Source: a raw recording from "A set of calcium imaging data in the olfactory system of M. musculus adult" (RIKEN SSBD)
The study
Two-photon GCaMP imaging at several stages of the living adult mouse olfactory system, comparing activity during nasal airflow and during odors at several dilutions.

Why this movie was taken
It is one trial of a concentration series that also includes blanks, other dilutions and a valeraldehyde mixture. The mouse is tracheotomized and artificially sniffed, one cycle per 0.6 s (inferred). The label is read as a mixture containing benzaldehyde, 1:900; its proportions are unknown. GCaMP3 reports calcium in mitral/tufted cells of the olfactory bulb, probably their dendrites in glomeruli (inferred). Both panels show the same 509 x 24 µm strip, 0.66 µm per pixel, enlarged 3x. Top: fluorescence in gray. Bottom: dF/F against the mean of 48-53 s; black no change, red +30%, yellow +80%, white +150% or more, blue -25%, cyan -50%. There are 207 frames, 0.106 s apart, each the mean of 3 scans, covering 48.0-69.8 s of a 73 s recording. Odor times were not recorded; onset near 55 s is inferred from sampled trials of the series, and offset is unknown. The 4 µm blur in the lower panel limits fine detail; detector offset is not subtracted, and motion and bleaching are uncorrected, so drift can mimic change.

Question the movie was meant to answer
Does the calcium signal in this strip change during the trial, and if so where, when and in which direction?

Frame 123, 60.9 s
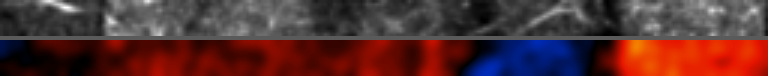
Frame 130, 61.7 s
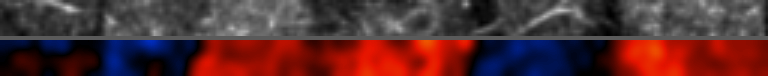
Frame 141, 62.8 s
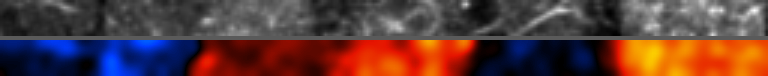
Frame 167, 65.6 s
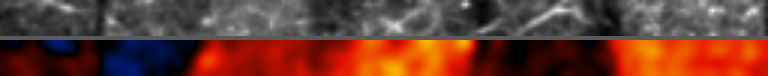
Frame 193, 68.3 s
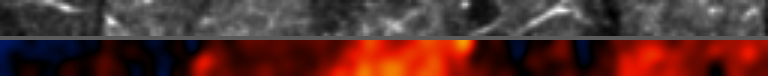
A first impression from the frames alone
The late excitation starts before the excited glomeruli collapse, so it may not be a true OFF response. Frames and notes: the neuropil rises from about 3% at 60.3 s to 15% at 60.9 s, while the far glomerulus still peaks near 71% and the second near 36% at 60.6 s. Those collapse only at 61.2-61.7 s. The neuropil then holds about 30-50% to the end with little sniff modulation. Inference: this could be a delayed odor response, escape from suppression, or a response to falling concentration detected earlier here. In a mixture, one component antagonizing the receptor could clear before an agonist, giving suppression followed by long excitation. Valve time is unknown, so an earlier offset with sluggish collapse elsewhere is also possible.

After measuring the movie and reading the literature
Silenced patch lights up as odor leaves
A patch of mouse smell-center tissue that an odor first quiets brightens strongly around the sniff in which its neighbors stop responding, in four of four odor trials and not in one blank, and its small apparent head start is too uncertain to argue against a response to odor ending.

The decisive test cannot be run: no valve trace exists and pulse length was apparently not varied. What follows narrows the question without closing it.

A strip of olfactory bulb was imaged while an artificially sniffing mouse received an odor mixture. Two glomeruli were excited; the dim neuropil around a ring-like profile was not. The first reader saw this neuropil brighten before the excited glomeruli collapsed and asked whether it was a true OFF response.

The brightening is real. The neuropil was 4% at 60.3 s, 15% at 60.9 s and 39% at 61.9 s, while the excited glomeruli still peaked at 70% and 35% at 60.6 s. It did not start from rest: it was first suppressed to -9%, then crept just above baseline by 59.5 s. Suppression, ramp and step recur in 4 of 4 odor trials. In the one blank the largest similar rise was 4 points, against 31 here.

The order is much less secure. At 2.5 SD the neuropil led the second glomerulus by about 0.2 s, two frames, in 3 of 4 trials and lagged by 0.32 s in the fourth. At 4 SD only 1 of 4 kept a lead. The early rise beyond the ramp was clear in one trial, marginal in two and absent in one. The detector also fired falsely in 1 of 17 blank windows for the neuropil.

Nor would a short lead exclude an OFF response. The second glomerulus is driven once per sniff and shows missing odor only when an inhalation fails. Simulating one shared odor end gave leads of 0.2 s or more in 6-52% of runs, depending on trial; it rests on assumed kinetics and does not reproduce the lag in the fourth trial.

I favor excitation at odor end after suppression and partial recovery, about 70%. Half-rise fell at 61.20-61.31 s and the neighbor's half-fall at 61.18-61.38 s across four trials, on smoothed traces. Escape from suppression at a fixed delay fits too, about 15%. An antagonist clearing first is less likely, since timing barely changed between two mixture labels, but components were not tested alone. The circuit mechanism is untested.

The source paper was not found in the open literature. Nearest known is PMC3578271: juxtaglomerular OFF cells tracked odor duration and inhibited cells rebounded. What remains new is the same sequence in mitral/tufted neuropil, with a plateau of at least 8 s in the two benzaldehyde-mixture trials; in valeraldehyde-mixture 1:900 it fell to 12%. It is one mouse and one strip.

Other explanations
(1) Delayed response or escape from suppression at a fixed latency, coinciding with odor end: about 15%. For: ramp from about 57.5 s, small lead in 3 of 4 trials at 2.5 SD. Against: step straddles the neighbors' collapse in 4 of 4, and suppressed glomerulus F and neuropil C also step up at about that time. Not excluded, since pulse length was not varied.
(2) Mixture antagonist clearing before agonist at the receptor: about 6%. For: predicts suppression then excitation. Against: similar step timing in all four trials of two mixture labels. Untested: components alone and sensory-axon imaging.
(3) R detects falling concentration earlier than B and G: about 5%. For: lead in 3 of 4 at 2.5 SD. Against: lead vanishes or reverses in 3 of 4 at 4 SD. Needs a concentration trace.
(4) Motion, focus or bleaching: about 2%. Against: 4 of 4 odor trials, 0 of 1 blank; shifts below 0.5 px in the main movie; R pattern correlation 0.92-0.99; B and G fall while R rises. B's own pattern correlation drops to 0.73 in Bz300 as it loses its response, so the check is weak there.
(5) Anything else: about 2%.

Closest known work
Nearest: PMC3578271 (opened, passages). Mouse juxtaglomerular OFF cells whose latency grew with odor duration, and rebound above prestimulus firing in 4 of 7 odor-inhibited neurons. Same: suppression followed by offset excitation. Differs: juxtaglomerular cells, typically 2 s pulses, known timing. Left as new: the same sequence in mitral/tufted neuropil, with a within-odor ramp and a plateau of at least 8 s in the two benzaldehyde-mixture trials.
PMC4219419 (opened, passages): mitral cells occasionally show off-responses; none in almost 1000 tufted cell-odor pairs.
PMC8059884 (opened, passages): suppressive and facilitating glutamate input to mitral/tufted dendrites; no offset rebound in passages read.
PMC7335155 (opened, passages): widespread mixture antagonism in sensory neurons; no offset timing in passages read.
PMC3610170 (opened, passages): offset sniff bursts can look like offset responses in awake mice; here sniffing is artificial.
PMC8085013 (opened, passages): receptor antagonism depends on assay; no offset excitation in passages read.
PMC8127944 (opened, passages): plume tracking; offset excluded from analysis.

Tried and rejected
Grayscale inversion inflated dF/F (R about 100% instead of 40%) because display black is subtracted; used for shape only. Sliding sniff averages put R's 20% rise 0.07-0.24 s before B's 20% fall in 4 of 4, but a 0.6 s window smears events and the ramp biases R early. A claim of a robust 0.2 s lead was rejected after the threshold sweep. G as offset marker was rejected: it has a second late component in the benzaldehyde trials.
Processing: frames average 3 scans (0.106 s), so a 0.2 s lead is two frames and could come from sampling, threshold and the lagged detector. The 48-53 s baseline sets percentages, and unsubtracted detector offset compresses dF/F in dim R. The movie excerpt starts at 48 s and ends at 69.8 s, so the end of the plateau is not seen. None of these would create a 31-point step absent from the blank.

